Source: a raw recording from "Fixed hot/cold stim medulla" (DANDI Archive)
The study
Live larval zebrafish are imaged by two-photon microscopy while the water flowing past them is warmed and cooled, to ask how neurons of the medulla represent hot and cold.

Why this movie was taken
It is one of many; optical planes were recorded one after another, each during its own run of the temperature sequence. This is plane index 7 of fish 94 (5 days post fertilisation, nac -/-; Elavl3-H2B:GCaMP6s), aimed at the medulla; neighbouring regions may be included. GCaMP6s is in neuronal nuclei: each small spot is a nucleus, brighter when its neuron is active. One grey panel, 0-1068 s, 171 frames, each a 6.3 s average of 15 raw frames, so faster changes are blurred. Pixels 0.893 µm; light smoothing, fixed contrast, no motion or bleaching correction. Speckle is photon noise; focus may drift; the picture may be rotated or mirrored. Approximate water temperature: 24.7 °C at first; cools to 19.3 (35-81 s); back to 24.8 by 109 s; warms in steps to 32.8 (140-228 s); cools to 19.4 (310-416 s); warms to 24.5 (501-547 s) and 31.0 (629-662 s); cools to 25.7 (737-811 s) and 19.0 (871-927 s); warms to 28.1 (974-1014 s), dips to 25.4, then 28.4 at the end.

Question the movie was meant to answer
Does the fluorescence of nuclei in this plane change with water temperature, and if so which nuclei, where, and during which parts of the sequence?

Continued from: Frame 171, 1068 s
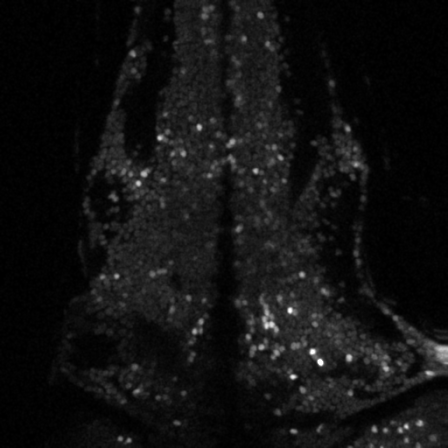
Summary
Medullary neurons receive thermal input from the skin, largely through trigeminal afferents as known from other work, and help drive swimming. Here their activity changed in overlapping waves.
- Cooling: At the first cooling, nuclei in the caudal midline bands, lateral groups and one-sided rostral cluster brightened from 43-50 s, then faded from 75-88 s. Surges recurred at 389-421 s and 873-911 s, each after the water had gone below about 24 °C. Cooling at warmer levels produced only a small band rise (339-357 s) or no surge (737-811 s). Each surge faded near the end of cooling, suggesting adaptation.
- Heating: Lateral groups and the rostral cluster brightened at 207-220 s and 653-678 s, with much of the activity persisting. Near 32.8 °C (226-260 s) activity also spread through the usually dim medulla opposite the cluster, to about 1.6 times its earlier mean; at 31 °C it did not. Swimming may contribute.
- Rewarming from cold: Most of the field quieted. Caudal bands were then active at 107-138 s, 559-622 s and 999-1011 s, as strongly as in cooling.

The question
Yes, for some nuclei. The brain moves through focus in step with water temperature, so similar temperature histories tend to bring back the same cells; recurrence alone is not proof of a response. The best-supported responders change among recognisable neighbours:
- Heat: nuclei in the lateral group opposite the cluster switch on near 28-29 °C (157-170 and 646-653 s) and off at about 27-25 °C on cooling (351-377 and 778-803 s).
- Cold: a rostral-margin nucleus is most intense near 75-101, 421-515 and 917-992 s. Nuclei at the caudal end of the lateral group opposite the cluster join late in the two long cold holds.
- Warming onset: a far-lateral pair brightens at 515-534 and 986-992 s only briefly.

The caudal bands and lateral groups respond broadly below about 24 °C, best seen in fairly steady tissue at 377-415 and 873-911 s. Two other fish in the same dataset, imaged in other planes, also brightened once cooling passed about 24 °C and not during the ramp from about 32 to 25 °C, so temperature reached seems to matter more than cooling rate. Plane shifts still prevent following most nuclei throughout, and swimming was not recorded here.

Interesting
1. The caudal bands are active in cold-going cooling and equally at moderate temperature after rewarming. They may combine thermal input with arousal or motor drive. The cooling rise is fairly certain; its cause is not, and the bands also dipped by a quarter at 25-31 s without a temperature change. The post-rewarming depth is visited at no contrasting temperature, so that phase is unproven as a thermal response. Recording tail movements, refocusing during ramps and imaging paralysed fish would separate these.

2. The rostral cluster's bright column is active in heat and cold but dips at all three rewarmings from cold (88, 502-547 and 986-992 s). Transient inhibition of tonically active neurons is possible. The first and third dips are sharp; the second began before warming, and the later recoveries coincide with plane shifts. I am moderately sure of the dips and unsure of the mechanism. Repeated warming steps with volumetric tracking, then blocking inhibition, would test it.

3. The far-lateral pair lights up twice, about 12-20 s into warming, at the same positions and near 20-22 °C, then fades while warming continues. These are probably warming-onset neurons, or neurons crossed by a narrow temperature window only when warming. Confidence is fairly good that they are the same cells; two events in one fish cannot separate rate from level. Many warming onsets from different starting temperatures, with a second nuclear marker, would.

